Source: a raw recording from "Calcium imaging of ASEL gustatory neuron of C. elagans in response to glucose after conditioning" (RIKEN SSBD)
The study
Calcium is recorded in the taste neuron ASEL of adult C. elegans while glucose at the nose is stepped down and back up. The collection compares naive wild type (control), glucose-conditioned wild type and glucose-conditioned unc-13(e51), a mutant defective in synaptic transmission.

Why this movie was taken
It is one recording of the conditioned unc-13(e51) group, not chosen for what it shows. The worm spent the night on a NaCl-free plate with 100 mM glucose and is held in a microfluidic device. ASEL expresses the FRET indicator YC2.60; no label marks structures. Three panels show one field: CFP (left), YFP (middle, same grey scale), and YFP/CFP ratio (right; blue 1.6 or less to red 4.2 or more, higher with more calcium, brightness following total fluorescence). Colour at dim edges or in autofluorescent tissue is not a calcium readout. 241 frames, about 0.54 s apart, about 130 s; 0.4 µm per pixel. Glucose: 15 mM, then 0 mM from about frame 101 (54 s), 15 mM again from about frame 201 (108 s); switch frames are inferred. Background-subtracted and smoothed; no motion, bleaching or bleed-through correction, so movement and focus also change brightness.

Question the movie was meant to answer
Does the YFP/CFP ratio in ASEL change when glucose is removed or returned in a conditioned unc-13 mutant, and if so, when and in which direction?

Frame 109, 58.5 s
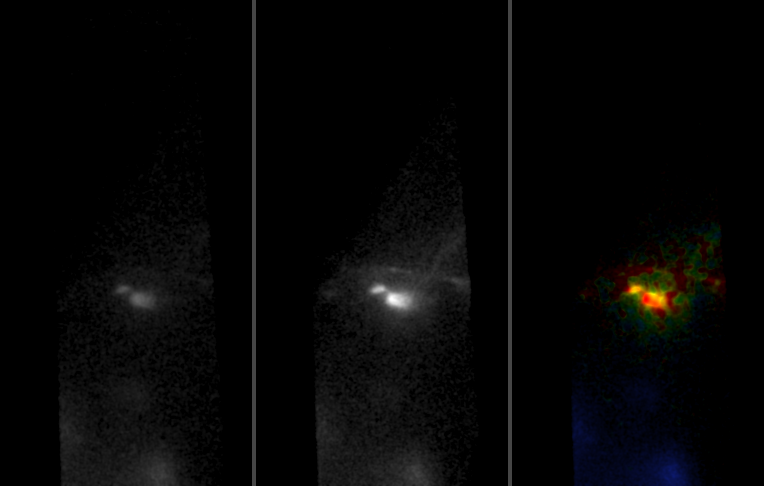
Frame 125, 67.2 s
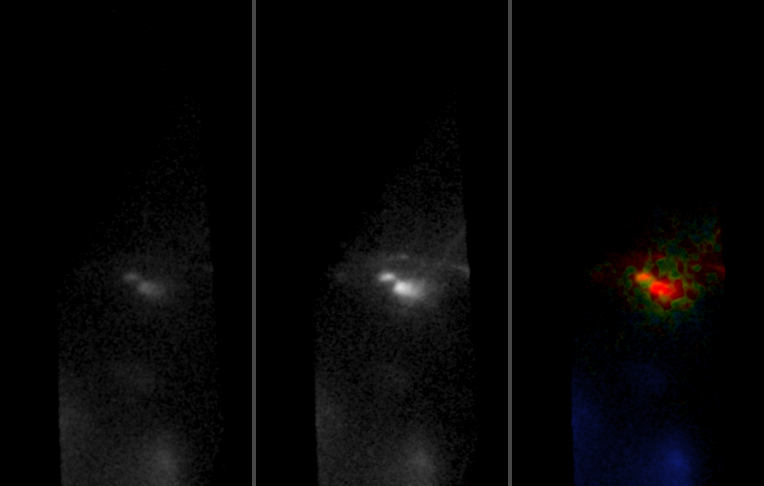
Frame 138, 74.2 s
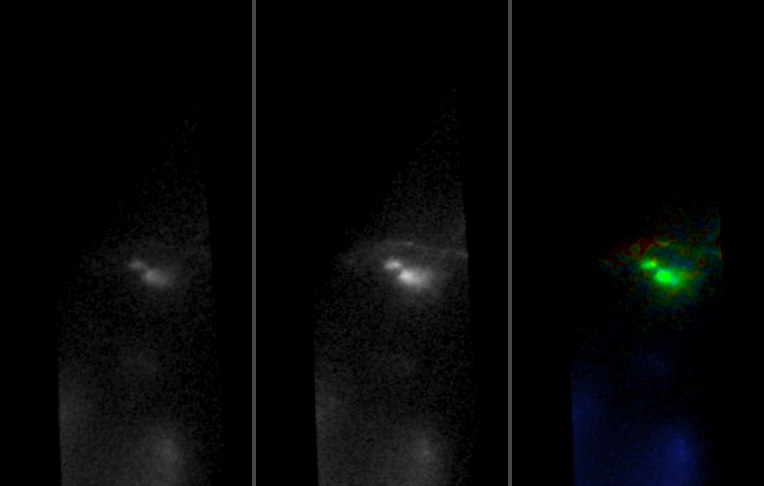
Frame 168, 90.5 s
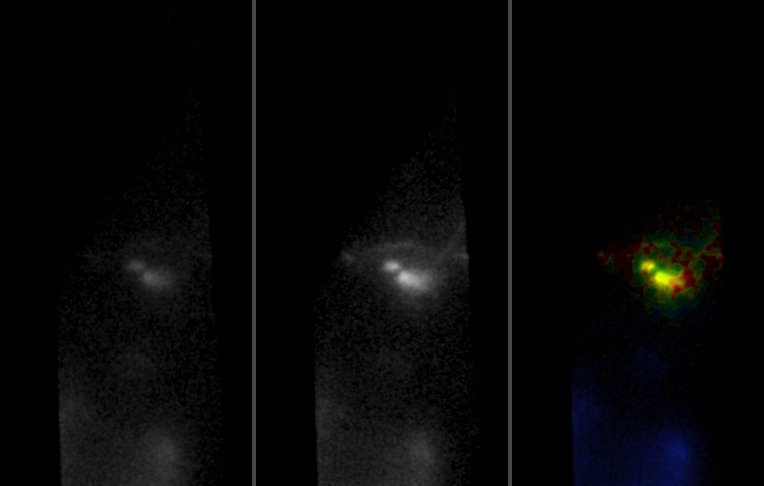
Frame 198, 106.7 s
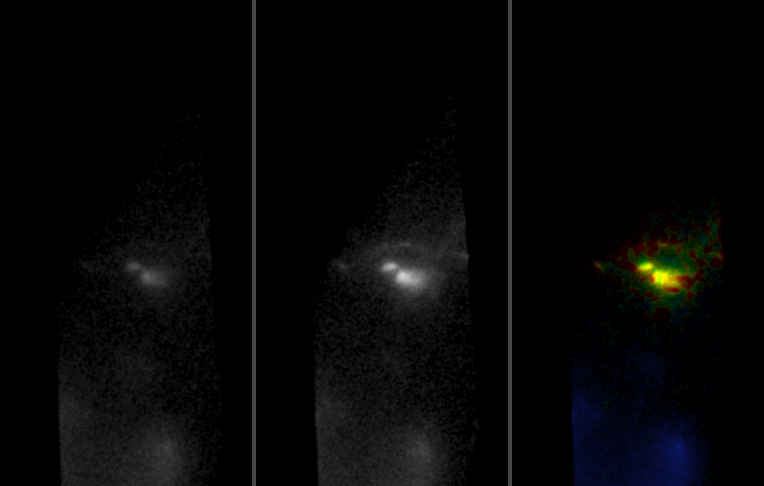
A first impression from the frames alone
ASEL calcium repeatedly collapses and recovers without any solution change. In constant zero glucose, the soma ratio is about 4.1 at 60 s and 3.5 at 63-64 s, returns to the scale limit at 67 s, then falls to about 2.6 by 78.5 s. It reaches 3.1 at 81 s, drops to about 2.3 at 84-85.6 s, recovers to 3.6 by 88.8 s and dips to 2.9 at 95 s. Trough spacing is irregular, roughly 15, 7 and 10 s. CFP and YFP move in opposite directions in the main swings. The 85 s fall nearly reaches the pre-removal baseline and then reverses within about 3 s, which is not simple adaptation. Inference: removing glucose may put ASEL into an excitable regime in which channels inactivate and recover, or stores cycle. With unc-13 reducing fast synaptic input, an intrinsic, gap-junction or peptide source becomes more likely. Another conditioned unc-13 worm swings with glucose present, so zero glucose is not the only permissive state.

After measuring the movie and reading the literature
Taste neuron's calcium swings without a scheduled change
After sugar was removed, the sugar-sensing taste neuron of a worm with impaired nerve signalling did not stay steadily active but dropped and recovered at least twice, and probably three times, with no scheduled change of solution; the cause is untested, and uneven flow of liquid at the nose could have produced it.

Two tests that the causal claim needs could not be run: a record of glucose at the nose, and any manipulation of channels, peptides or gap junctions. What follows therefore supports the observation more than its explanation.

ASEL is a taste neuron that switches on when glucose falls. In this conditioned unc-13 worm it switched on but did not hold. Its YFP/CFP ratio climbed to about 4.2, fell to 2.6 by 78 s, reached 3.1, fell to 2.3 at 85.6 s, rebounded to 3.6 by 89 s, dipped to 2.9 at 95 s and settled near 3.6 until glucose returned. Two of the four reported troughs pass a strict test of size and opposite CFP/YFP change on both flanks; the 78 s trough has the right signs but a small recovery; the 63 s dip is mainly a YFP loss with blurring.

These are very probably calcium changes. Motion and sharpness explain about 5% of the fast signal, gut in the same frames is flat, and a background error would have to be 32% of the soma's CFP. The display clips YFP only before 62 s in this window, so neither the processing nor excerpting of frames makes the later troughs. Against a perfect case, whole-epoch channel anticorrelation is only -0.31 and the soma dims and blurs between 60 and 85 s.

Across six movies, four worms have clean unscheduled troughs: two of three unc-13, in zero glucose, and two of three wild type, in 15 mM. Wild-type troughs in zero glucose are clean on one flank only, and unc13_3 is nearly flat, though slightly clipped. So swings as such need neither the mutation nor zero glucose, but an effect of zero glucose within unc-13 is not excluded by so few worms. Persistence in unc-13 suggests that fast synaptic input is not required (inference).

The rival I cannot remove is the stimulus. Unscheduled falls and rises are about as fast as those caused by real glucose return and removal, as if liquid at the nose had briefly mixed. I give endogenous activity about 57%, delivery 35%, optics 8%.

The source paper, PMC10503759, found by search, plots averages and per-worm summary points and says calcium remained high in low glucose; I found no mention of single-worm swings, but its raw-data table was not readable. Averaging unsynchronised swings would hide them (inference). The nearest paper opened reports stochastic AWA pulses persisting in release mutants (PMC6054637). Regenerative EGL-19-dependent depolarisation is known in ASEL (PMC6401061). Left as new is only repeated ASEL drops and recoveries in nominally constant solution, which ten searches did not find in print.

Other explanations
1. Real glucose or pressure fluctuation at the nose, about 35%. For: over 2.2 s windows the fastest unscheduled fall (-0.106/s in ln R) and rise (+0.129/s) resemble the real return (-0.086/s) and removal (+0.162/s). Against: soma nearly still in the 81-96 s swings; unc13_3 steady under the same protocol (but its YFP clips in 31 frames of 0 mM, at most 18 px, so its flatness is slightly helped by clipping). Not testable here.
2. Motion, focus, background or clipping, about 8%. For: blur and dimming from 60 to 85 s; the 63 s dip is YFP-led; y-position correlation 0.32. Against: shift test p = 0.82, opposite channels, 32% offset needed.
3. Simple adaptation or bleaching. Against: recovery at 86-89 s and a sustained 3.6 from 103 s.
4. unc-13-specific state in zero glucose. For: clean 0 mM troughs in 2 of 3 unc-13 and 0 of 3 wild type. Against: too few worms; wild type swings in 15 mM, and has one-flank troughs in 0 mM.
5. Excitation light acting on the neuron: constant illumination (gut varies about 2%) could set tone, not timing; untested.

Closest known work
PMC6054637 (opened), nearest: AWA pulses stochastically in rising diacetyl gradients, also in mutants defective in neurotransmitter or neuropeptide release. Same: irregular calcium events in a chemosensory neuron with impaired synaptic release. Differs: AWA not ASEL; pulses last tens of seconds in a changing gradient; a constant step gave one response. Left as new: repeated drops and recoveries in ASEL in nominally constant solution.

PMC10503759 (opened): source paper; ASEL response to glucose removal, averages only.

PMC6401061 (opened): ASEL all-or-none depolarisation requiring EGL-19. Same cell and a possible mechanism; evoked by NaCl, depolarisation continues during the stimulus; no repeated swings found.

PMC8429449 (opened by keyword): ASEL adaptation to NaCl; no unscheduled swings found. PMC7834019 and PMC9142520 (opened by keyword): ASER; nothing on this found.

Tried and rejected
Motion/focus regression with shift null: no link. Background offset: would need 32% of soma CFP. Repeated frames: none in any movie. Saturation: present at the early peak, not in the troughs; this corrects a first three-frame check that saw none. Small body as independent evidence: rejected, haze follows too. The 63 s dip as a clean FRET event: rejected. Wild-type 0 mM troughs as clean repeats: rejected on the two-flank test. unc13_4's 68 s trough: rise fails the two-flank test, at a movement jump. Swings in glucose in another unc-13 worm, as the reader says: none clean in unc13_3 or unc13_4; unc13_1 not opened. I opened 5 of 8 other movies. A guessed id (PMC5705685) was an unrelated paper.

